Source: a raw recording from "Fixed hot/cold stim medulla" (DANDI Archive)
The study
Live larval zebrafish are imaged by two-photon microscopy while the water flowing past them is warmed and cooled, to ask how neurons of the medulla represent hot and cold.

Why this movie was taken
It is one of many optical planes recorded one after another, each during its own run of the temperature sequence; it was not chosen for what it shows. Fish 88, 6 days post fertilisation, nac -/-; Elavl3-H2B:GCaMP6s; plane index 12, aimed at the medulla, possibly including neighbouring regions. The indicator sits in neuronal nuclei: each small spot is a nucleus, brighter when its neuron is active. One grey panel, 171 frames, 0-1068 s, each a 6.3 s average of 15 raw frames, so faster events are blurred. Pixels 0.893 µm. Fixed contrast, light smoothing, no motion or bleaching correction; the focal plane may drift, fine speckle is photon noise, and the picture may be rotated or mirrored. Approximate temperatures (°C): 24.7 at 0 s; 18.6 at 77; 25.0 at 102; 24.0 at 136; 30.7 at 161; 28.6 at 194; 33.5 at 215; 32.3 at 249, held to 319; 18.5 at 414, held to 497; 25 at 542-627; 32 at 659-734; 25.5 at 808; 24.2 at 868; 18.4 at 920, held to 970; 28.6 at 1005, 29.0 to 1021; 25.3 at 1051; 30.1 at 1068.

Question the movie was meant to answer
Does nuclear calcium signal change with water temperature in this plane, and if so, where, when and in which direction?

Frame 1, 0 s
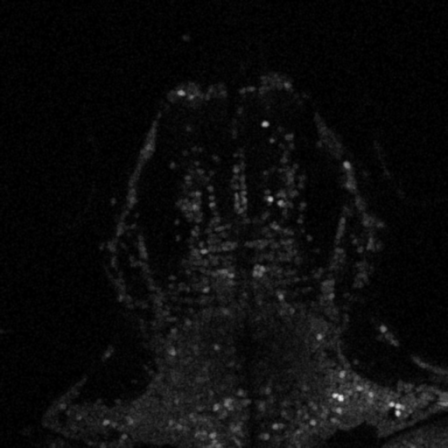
This plane cuts through the hindbrain of a larval zebrafish, its two halves mirrored across a dark midline seam. Neuronal nuclei line up in longitudinal columns beside the midline and in transverse rows further along, separated by dark territories that are probably mostly neuropil, where a nuclear indicator leaves little signal. The tapering part is the medulla: in other planes of this fish the same end narrows into the spinal cord, whereas here the plane probably leaves the tissue first. The broad, densely packed part that flares sideways is therefore more rostral hindbrain, near the cerebellum, though its exact identity is not certain.

In larval zebrafish, other work shows that trigeminal sensory neurons detect warming and cooling and carry that information into the hindbrain, where some neurons follow temperature level, others its change, and others the swimming it provokes. When such a neuron fires, calcium reaches the nucleus and H2B:GCaMP6s brightens, then fades over seconds. The experiment will cool and warm the flow to test which neurons respond, and in which direction.

The fish now sits at 24.7 °C, before the first cooling. Most nuclei are dim, while a few in the medullary columns and small clusters in the flared region, more on one side, are bright. These could be spontaneously active or simply rich in indicator; one frame cannot tell, so this is only a starting point.

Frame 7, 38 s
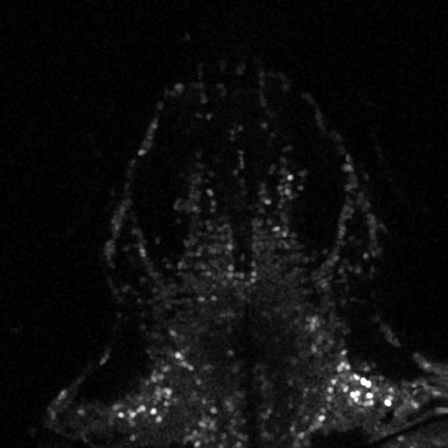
Neurons in the lateral flared region switch on together within about the first degree of clear cooling: the water is near 23 °C at 38 s, after sitting at about 24 °C until 25–29 s. On one side a tight cluster at the junction with the narrower hindbrain is still at its resting signal at 25 s, begins to rise by 31 s and holds the brightest nuclei in the plane at 38 s. A weaker, sparser cluster in the matching place across the midline rises over the same two steps. Surrounding tissue holds steady over these seconds, so the rise reports calcium entering those nuclei, not drift.

Both sides joining in suggests shared drive, perhaps cold input relayed from the trigeminal system. So small a fall makes a true cold threshold a less natural reading than sensitivity to falling temperature. Swimming or arousal triggered by cooling could do the same, and one cooling cannot separate them. Most medullary nuclei show no comparable rise; a few in the columns stay bright.

The focal plane shifted over roughly the first 19 s, opening a dark midline gap between medullary nuclei, so 19–25 s is a better single-cell baseline than 0 s.

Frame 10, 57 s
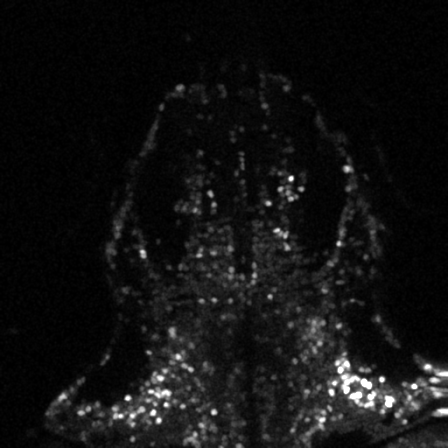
The cold-associated response builds and spreads as the water cools, to roughly 21 °C. In the flared region, nuclei already bright at 38 s stay bright or climb further, and neighbours join until the stronger cluster is almost continuous. The opposite side also gains many active nuclei but remains weaker. Such persistence makes a single brief swim or startle an unlikely cause. Neurons following falling temperature or the growing cold would behave this way, but so would repeated swimming or lasting arousal, and slow nuclear calcium clearance would help the signal accumulate.

A few medullary nuclei now brighten too, mainly in the lateral column on the same side as the stronger cluster, and a looser patch beside that cluster rises with its mirror counterpart. These smaller changes are less secure: from about 50 s a thin curved structure outside the hindbrain comes into view while faint tissue at the tapered end fades, so the plane has shifted slightly.

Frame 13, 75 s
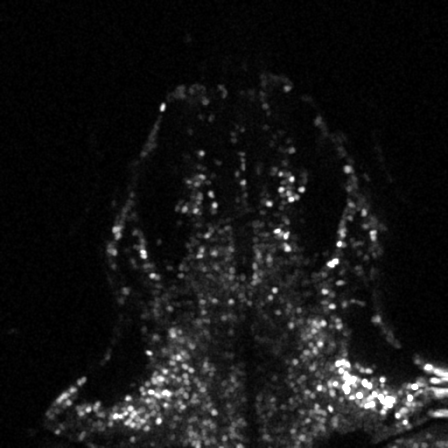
The cold-associated activity broadens into a bilateral response as the water nears its coldest point, about 18.6 °C. On the weaker side of the flared region, and in tissue closer to the midline on both sides, many dim nuclei brighten, most clearly by 75 s. The stronger cluster stays bright and fills in, but its brightest nuclei are at the display ceiling, so further climbing there would be hidden.

Medullary neurons now join on both sides: the lateral column opposite the stronger cluster catches up, weakening the earlier one-sided picture. Nuclei along the lateral margins also rise, including a pair that builds steadily from 63 s and a weaker counterpart across the midline. The thin curved structure and outer tissue change little, so a focal shift explains this poorly.

Late recruits may need stronger cold or accumulate input slowly; mounting arousal or swimming could equally recruit them. Rewarming should help: cold-level cells should fade gradually, though slow nuclear calcium will delay them.

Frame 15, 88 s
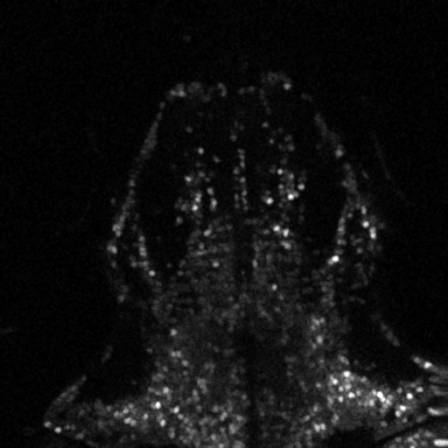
Rewarming has begun, to about 20 °C by 82 s and roughly 21.5 °C by 88 s, and the cold-associated activity appears to subside, although tissue movement accounts for part of the drop. At 82 s most of the same cells are still recognisable. The weaker flared cluster and many lateral nuclei dim modestly, while the core of the stronger cluster stays at the display ceiling. This would fit excitation easing while nuclear calcium clears slowly, but it could also be an early shift in depth.

By 88 s the plane has clearly moved: lateral nuclei disappear, transverse rows and paired midline files sharpen, and structures along the outer edge are replaced by others. The large loss in both flared clusters therefore cannot be read as switching off. Bright nuclei persist in the stronger cluster, so that region may still be active, but they need not be the same cells.

This leaves cold level, cooling rate and behaviour unseparated; later coolings will be the better test. The shift may follow a movement by the fish or thermal drift.

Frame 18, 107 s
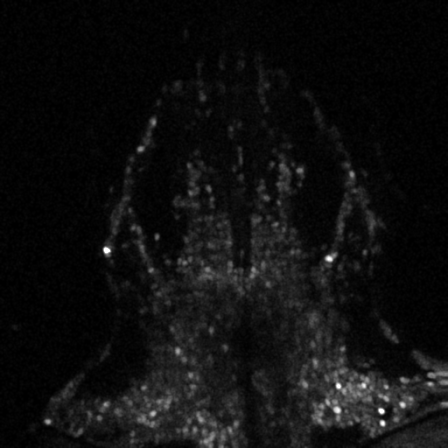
The cold-recruited population mostly falls quiet as rewarming reaches about 25 °C near 102 s, and part of this fall is probably a real loss of activity. The clearest step is from 88 to 94 s: both flared clusters and a bright group of medullary nuclei beside the midline dim, while the surrounding transverse rows stay recognisable and a bright nucleus at the lateral edge barely changes. Falling cold drive, followed by calcium clearing from the nuclei, would fit; so would the end of cold-evoked swimming, and a small depth change may exaggerate the loss.

The quiet is then interrupted. At 107 s, as warming ends, both flared regions and a band of medullary nuclei across the inner end of the midline gap brighten in one step. Nuclei blur in the same frame, so a brief swim or struggle, moving the tissue and activating neurons together, is a likely cause. A warming-evoked response is also possible.

After about 101 s the plane moves: transverse rows blur, the midline gap lengthens and new files appear at the tapered end. The moving plane also makes new bright spots along the outer margin ambiguous, and no warming-activated group is secure.

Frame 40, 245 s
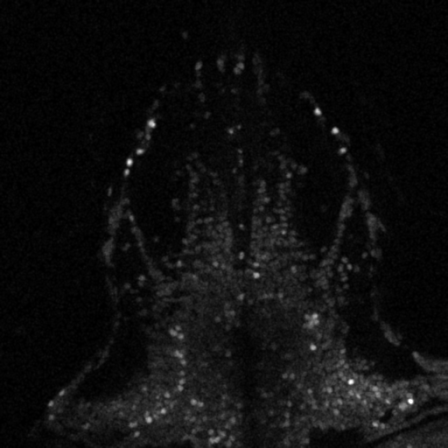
The first warming steps do not recruit the broad flared population that cooling did. As the water warms from about 24 °C at 132 s to 28 °C at 151 s, bright nuclei in and beside the stronger flared cluster dim, and most remain subdued at 201 s. Waning activity left from the cold, or suppression by warmth, could explain this.

An abrupt episode then breaks the quiet. At 207 s, during the fast warming and near 32 °C, tight groups of nuclei in both flared regions and medullary nuclei beside the midline on one side flash on within a single frame. The medullary group across the midline is bright by 220 s, at the peak near 33.8 °C, and most of the flash has faded by 232 s although the water is still above 33 °C. Such a sudden, brief, initially one-sided start fits a swim bout or turn better than a signal of heat level; a heat-evoked bout would join the two.

A small lateral hindbrain cluster and nuclei along both outer margins are brighter at 245 s, still above 32 °C, than at 201 s. That cluster was also visible at 132 s, so it is not purely heat-driven, and the marginal cells may not be central neurons.

The tissue shifts after each fast warming and then returns. Movement is therefore linked to temperature, so heat responses remain provisional.

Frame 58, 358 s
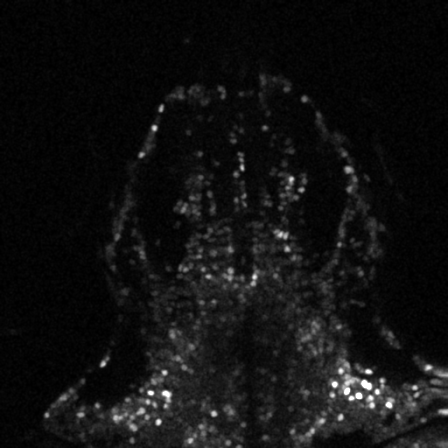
Cooling again recruits the flared hindbrain population, this time while the water is still warm. Through the hold near 32 °C both flared clusters stay mostly subdued, with only scattered nuclei changing. By 339 s, about 20 s into cooling and near 29 °C if the ramp is steady, a few nuclei in the stronger cluster and several on the opposite side brighten, as does a bilateral row of medullary nuclei flanking the midline. By 358 s, near 26.5 °C, many more have joined.

Because this population was largely quiet near 25 °C after rewarming, absolute cold alone explains it poorly. Falling temperature, or cooling relative to an adapted level, fits better; cooling-evoked swimming or arousal remains possible. The plane at 339 s still resembles 320 s, supporting a real onset, but it shifts by 358 s, so the final increase and the new lateral medullary spots are less secure.

The bright marginal nuclei faded by 264 s although the water stayed hot, so they show no sustained heat response.

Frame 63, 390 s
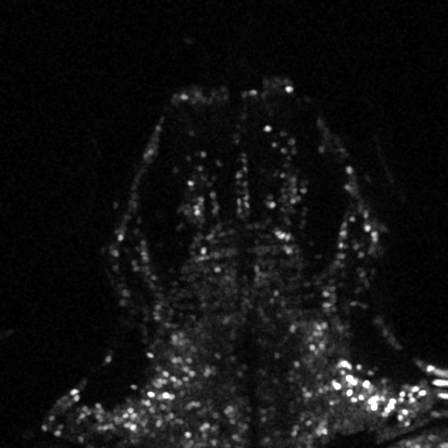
The flared hindbrain population keeps recruiting as the water cools from about 26.5 to 22 °C, if the ramp is steady. The stronger cluster extends sideways along the flare, while nuclei on the opposite side and nearer the midline brighten too. By 371 s the water is probably near 25 °C, yet both clusters are strongly active, whereas they were mostly quiet when rewarming reached that temperature. That history dependence strengthens the case for cooling or relative cold over absolute temperature, with cooling-evoked behaviour still possible. Continued growth could reflect deepening cold, late recruits or accumulating nuclear calcium.

The tissue changes depth gradually, mainly from 364 to 377 s: a bright midline pair and neighbouring medullary nuclei fade while outer nuclei are replaced, so those losses are not inhibition. The later lateral additions are more secure, because many landmarks persist from 377 to 390 s. A tight medullary group beside the rows stays bright throughout; a few column nuclei brighten late, but only provisionally.

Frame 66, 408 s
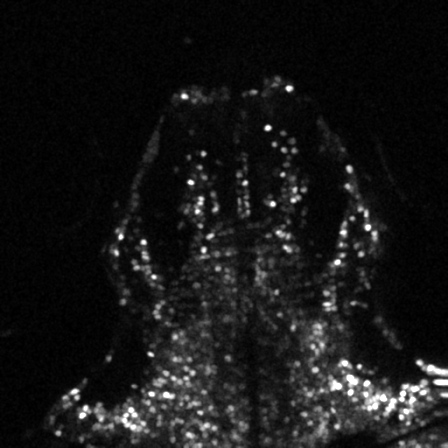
The cold-associated activity becomes more bilateral as the water nears its minimum, cooling from about 22 to 19.4 °C. The weaker flared cluster gains most visibly, and dim nuclei closer to the midline rise on both sides. The stronger cluster fills in, although its brightest nuclei remain at the display ceiling.

Files of nuclei along the lateral hindbrain also brighten on both sides, clearly by 396 s near 21 °C, and climb through 408 s. One nucleus near the inner end of a file climbs steadily from 396 to 408 s while close neighbours keep their positions, so calcium entry is more likely than drift there. Lateral nuclei also joined late in the first cooling, nearer 20 °C. If these are the same cells, they may need stronger cold than the flared cells, which began near 29 °C this time; the slightly warmer recruitment after this much longer fall allows some slow accumulation too, and mounting arousal remains possible.

A small depth change probably continues: transverse rows fade and finer medial texture appears. The tight medullary group's slight dimming is therefore not secure inhibition, and gains in the medullary columns remain provisional.

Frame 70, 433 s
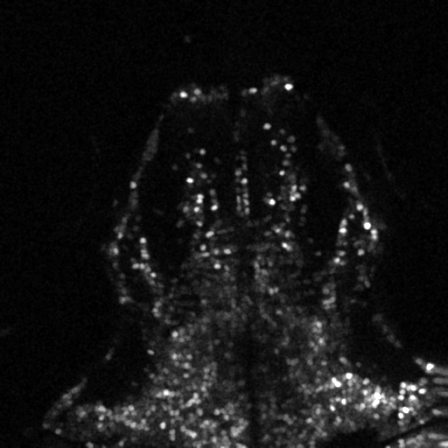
The flared hindbrain population starts to quiet once cooling stops, although the water stays at its coldest, about 18.5 °C from 414 s. Both clusters still look near their peak at 415 s. The weaker one then loses many bright nuclei by 421 s, and the stronger one thins progressively to 433 s, leaving a smaller bright core. Steady cold therefore does not sustain the full response, which favours sensitivity to falling temperature or adaptation to cold. Slow clearance of nuclear calcium would spread an abrupt drop in firing over this time. Cooling-evoked swimming that subsides remains possible.

The lateral files fade too, including the nucleus at an inner end that had climbed by 408 s, so these late recruits do not simply report cold level. Midline pairs and many medullary column nuclei change little, arguing against a general loss of signal. Still, flared texture blurs and elongated structures outside the hindbrain dim, so a small depth change probably exaggerates the decline.

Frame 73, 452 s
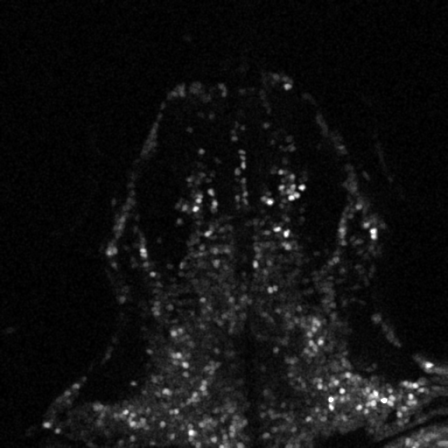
The cold-recruited flared population keeps quieting in the steady 18.5 °C water, and the loss is largely real. The stronger cluster barely changes from 433 to 440 s. By 446–452 s its nearly continuous core has broken into scattered bright nuclei, and the weaker cluster is sparser too. The plane at 452 s closely resembles that at 82 s, near the first cold minimum, when both clusters and the lateral files were far brighter, so depth alone cannot account for the difference. Similar cold therefore drives these cells less once the temperature stops falling, as adaptation or loss of cooling-rate drive predicts, with a few neurons still active. Subsiding behaviour would also fit.

Marginal nuclei fade, the paired midline files thin and the gap between the medullary halves opens over these steps, so some individual cells are exchanged and single-cell losses stay provisional. The lateral files dim as strongly as the flared clusters, whereas the medullary columns stay bright and the looser patches beside the clusters stand out more. Sustained cold activity in those cells is the simplest reading, though better focus could help.

The shift occurs at constant temperature, but it retraces the movement that accompanied the cooling, so delayed thermal settling probably explains it.

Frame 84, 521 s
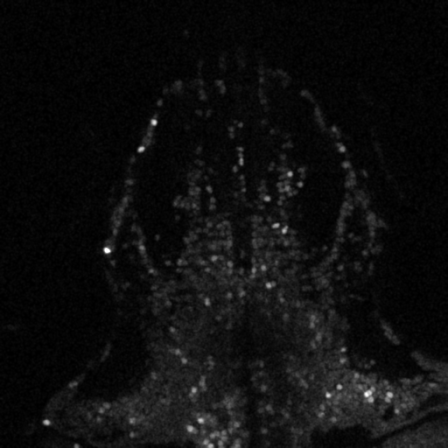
Steady cold separates two kinds of response. Through the hold near 18.5 °C the flared clusters sink close to their resting level, with only scattered nuclei bright, while the medullary columns, the tight group beside the rows and the looser patch beside the stronger cluster stay well above theirs to 496 s, over 80 s after cooling stopped. At 484 s the plane resembles that at 38–50 s, when the flared clusters were strongly active in milder but falling temperature. The flared cells therefore mainly follow cooling, whereas the others probably carry a slower, cold-level signal; continuing behaviour could also sustain them.

Rewarming begins after about 497 s, and the cold-sustained cells dim by 521 s, near 22 °C. Rows, midline gap and outer structures remain recognisable, so much of this is probably real loss of cold drive, though defocus may add to it. A few flared nuclei stay bright.

By 503 s, about 6 s into warming, nuclei on both sides of the medullary midline gap's inner end brighten sharply; they remain bright at 509 s and mostly fade by 521 s. This could be a brief warming-onset or swim-related response. Several nuclei along one outer margin are bright at 521 s; similar cells brightened in hot water, but whether they are neurons, and whether warming drives them, remains uncertain.

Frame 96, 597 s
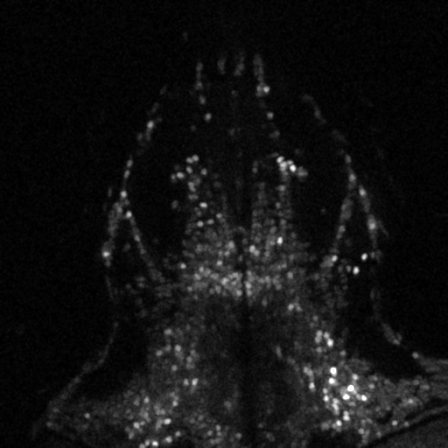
The hindbrain quiets after rewarming but shows two bursts, the second broad and without any scheduled temperature change. At 534–540 s, as the water reaches 25 °C, medullary nuclei around the midline gap's inner end light up as a band, and flared nuclei on both sides follow weakly; the band has dimmed by 547 s. From 559 to 584 s, at 25 °C in a steady plane, a few flared nuclei and some around the gap's inner end stay bright. By 597 s both flared regions, the medullary column tips and a band across the midline brighten together, while the dark territory between them stays dim. A very bright flared nucleus and a lateral pair keep their positions, so most of this jump is probably real calcium entry, with slight defocus possible.

Such sudden, widespread recruitment fits a swim bout or arousal, though tail movement is not shown; an unrecorded temperature fluctuation is less likely. Because it overlaps the cold-recruited regions, behaviour could contribute to the cooling responses too, although the same cells need not be involved and this burst is far shorter than those responses.

The tissue changed depth between 521 and about 559 s, so losses then are not inhibition. Marginal nuclei come and go even at constant temperature, weakening a simple heat response.

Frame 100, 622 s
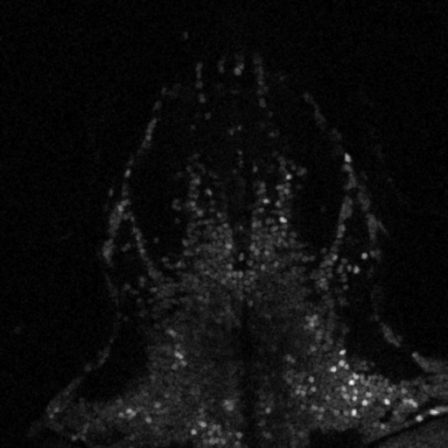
The broad bilateral activation is brief: most of the hindbrain quiets within one or two frames while the water stays at 25 °C, which suits a swim bout or arousal better than temperature drive. Medullary column tips and the weaker flared region dim sharply by 603 s. The stronger flared cluster fades more gradually, losing roughly half of its added signal every 6 s to 609 s. That smooth tail is what clearing nuclear calcium should look like, supports a real burst of firing at 597 s, and shows how quickly these nuclei fade once firing stops.

The band across the midline vanishes in a single step and falls below its level before the burst, and the rows and midline gap change with it. A depth shift therefore took part of that loss. A struggle could produce both activity and displacement.

From 609 to 622 s the plane is steadier. Several medullary nuclei around the gap's inner end, mainly on one side, brighten at 616 s and partly fade by 622 s. A similar transient at 503 s therefore need not signal warming onset. The few flared nuclei still bright may be spontaneously active or rich in indicator.

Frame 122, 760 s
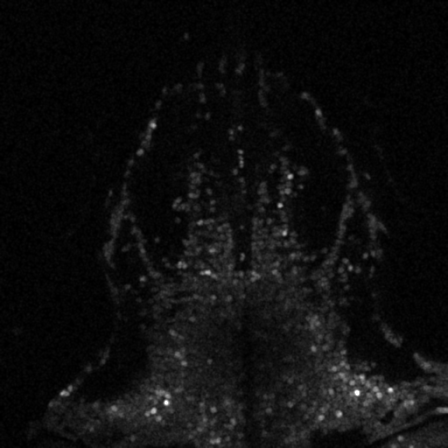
The flared hindbrain population begins to reactivate as the water cools from its hot hold. By 760 s, near 29.7 °C if the ramp is steady, a tight group on the weaker side and many nuclei in the stronger cluster are brighter than at 735 s, while the rows and midline gap match well, so real calcium entry is likely. This repeats the early onset near 29 °C at 339 s and again favours falling or relative temperature over absolute cold, although cooling-evoked behaviour remains possible.

Warming produced a different episode. At 647 s, near 29 °C, nuclei around the medullary gap and in both flared regions were bright but stretched into streaks, so the tissue moved within that average. A struggle or swim bout probably accompanied widespread firing. By 666 s most of it had subsided, with the depth changed too.

Through the hold near 32 °C, flared activity was mostly sparse, fluctuating in a few nuclei. Marginal spots brightened during warming, then faded by 735 s, showing no sustained heat response.

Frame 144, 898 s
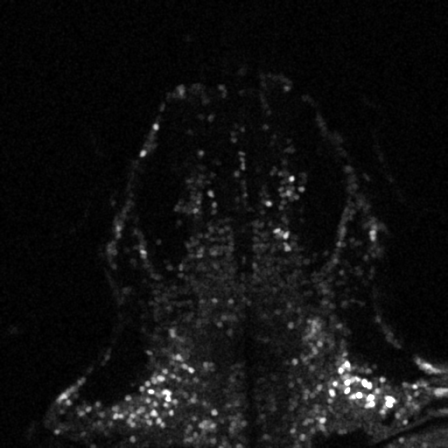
The flared hindbrain population switches on, off and on again, following the fall in temperature better than the temperature itself. Both clusters brighten by 785 s (near 27.5 °C if the ramp is steady) and stay active at 804 s. Once cooling slows to about 1 °C per minute, the weaker side dims by 829 s and the stronger by 854 s, near 24.5 °C. Fast cooling resumes around 868 s: a few stronger-cluster nuclei are bright by 873 s, and both sides recruit widely by 898 s, near 21 °C. Being active at 27.5 °C yet quiet at 24.5 °C argues against a simple cold threshold and favours cooling rate with adaptation, though cooling-evoked behaviour could follow the same schedule. The larger second response may reflect added cold drive or accumulating nuclear calcium.

By 898 s, medullary column nuclei, including the tight group beside the rows, and the looser lateral patches brighten too. Depth shifts around 829–854 s and again by 898 s make individual gains and losses provisional, but the bilateral pattern repeats earlier coolings.

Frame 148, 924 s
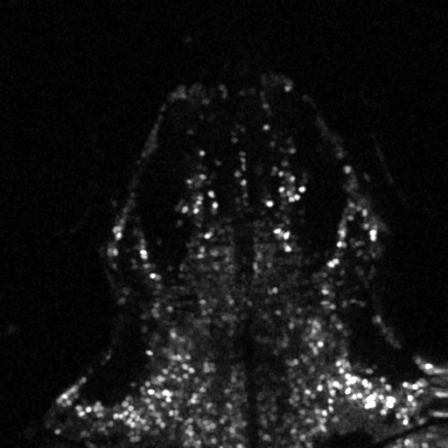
The cold-associated response reaches its widest extent of this cooling, on both sides, as the water falls from about 21 °C to its 18.4 °C minimum. The flared clusters fill in and many medial neighbours join, while the lateral files light up in sequence: a nucleus near one file's inner end brightens from 905 to 911 s, then a neighbouring group appears at 917 s and climbs by 924 s, with a counterpart across the midline. Medullary columns strengthen on both sides, mostly from 917 s.

The tight group beside the rows and nearby outer structures keep their positions, so much of this is probably calcium entry, although sharper nuclei and fading spots on one outer margin suggest a small depth change.

Lateral files have now joined late in three coolings with different starting temperatures and durations, reaching about half of their rise near 19–20 °C in the first, near 21–21.5 °C in the long second fall and near 19 °C here. That favours a need for stronger cold over slow accumulation alone, although the spread shows the threshold is not fixed, and their earlier fading at steady 18.5 °C implies adaptation as well. Cold-evoked arousal or swimming could still recruit them.

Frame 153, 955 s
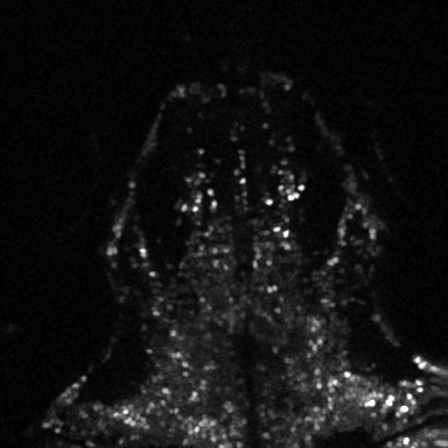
The flared hindbrain population quiets again once cooling stops, although the water stays near 18.4 °C from 920 s. Both clusters fade stepwise rather than all at once. The weaker one and its medial neighbours are already thinner by 936 s, while the stronger one keeps a dense core that breaks into scattered bright nuclei by 955 s. This repeats the decline at 415–452 s after a longer and somewhat faster cooling, strengthening the case for cooling-rate drive or adaptation. The stronger cluster needs over 30 s to lose about half of its signal, whereas after the brief burst at 597 s it halved in about 6 s, so firing itself probably tapers rather than stopping with the cooling. A cold-evoked bout of swimming that subsides would still fit.

The lateral files dim too: one inner-end pair stays bright to about 942 s, then weakens by 955 s. Many medullary column nuclei, including the tight group beside the rows, persist, arguing against general signal loss and again suggesting a more lasting cold signal there.

Transverse rows sharpen and a faint curved structure appears near the midline, so a depth change probably exaggerates the decline and makes the brighter nuclei beside the midline gap insecure as new responses.

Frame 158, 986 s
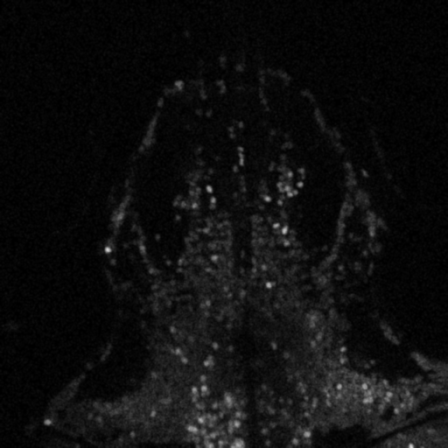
The cold-recruited population winds down in two stages. While the water still holds near 18.4 °C, to about 970 s, both flared clusters and the lateral files already dim stepwise, continuing the adaptation, or loss of cooling-rate drive, seen after the earlier cooling; the medullary columns and the tight group beside the rows hold on. Rewarming follows, slowly at first, reaching only about 21–22 °C by 986 s, and now those columns, the tight group and the looser lateral patches fade with most of the remaining flared nuclei. Losing residual cold drive would fit, as at 521 s, with nuclear calcium clearing behind it; cold-evoked behaviour ending would too.

The tissue also shifts: from 967 s the midline gap opens, and by 986 s bright tissue beside the flare disappears. Part of the loss is therefore depth, and warming may itself dim the indicator. Nuclei near the midline of the flared region stand out increasingly from about 967 s, before warming began, so they are no secure warm response.

No brief activation appears around the medullary gap's inner end, further weakening the 503 s transient as a warming-onset response.

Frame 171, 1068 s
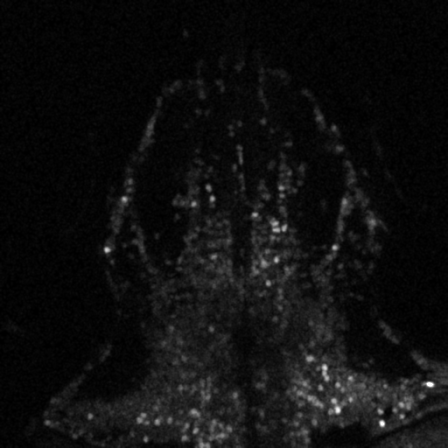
The flared hindbrain population answers the last, brief cooling only weakly, and its final activation comes during warming. As the water reaches about 29 °C at 1011 s, only scattered flared and medullary nuclei stay bright. Once cooling resumes, a few nuclei at the edge of the stronger cluster brighten from 1030 to 1049 s (about 28 to 25.5 °C), with no clear rise opposite. The plane moves steadily over these frames, and signal in the cluster gets no higher than in similar planes outside cooling, so recruitment here is doubtful. Earlier coolings fell as fast but went further or started nearer 24 °C, which suggests that rate alone does not set the response; the different depth could also hide the responding cells.

By 1068 s, near 30 °C and rising fast, both flared regions and medullary nuclei beside the midline, mainly on one side, are brighter. A warming-evoked swim or arousal, as suspected at 207 and 647 s, or warmth-responsive cells could explain this; a depth shift after 1055 s also contributes.

Marginal nuclei brighten in warm water again, but their identity remains unknown. Overall, this plane shows repeated bilateral cooling-associated activity in the flared region and a more lasting cold signal in medullary columns, while a distinct heat-responsive population remains unproven.

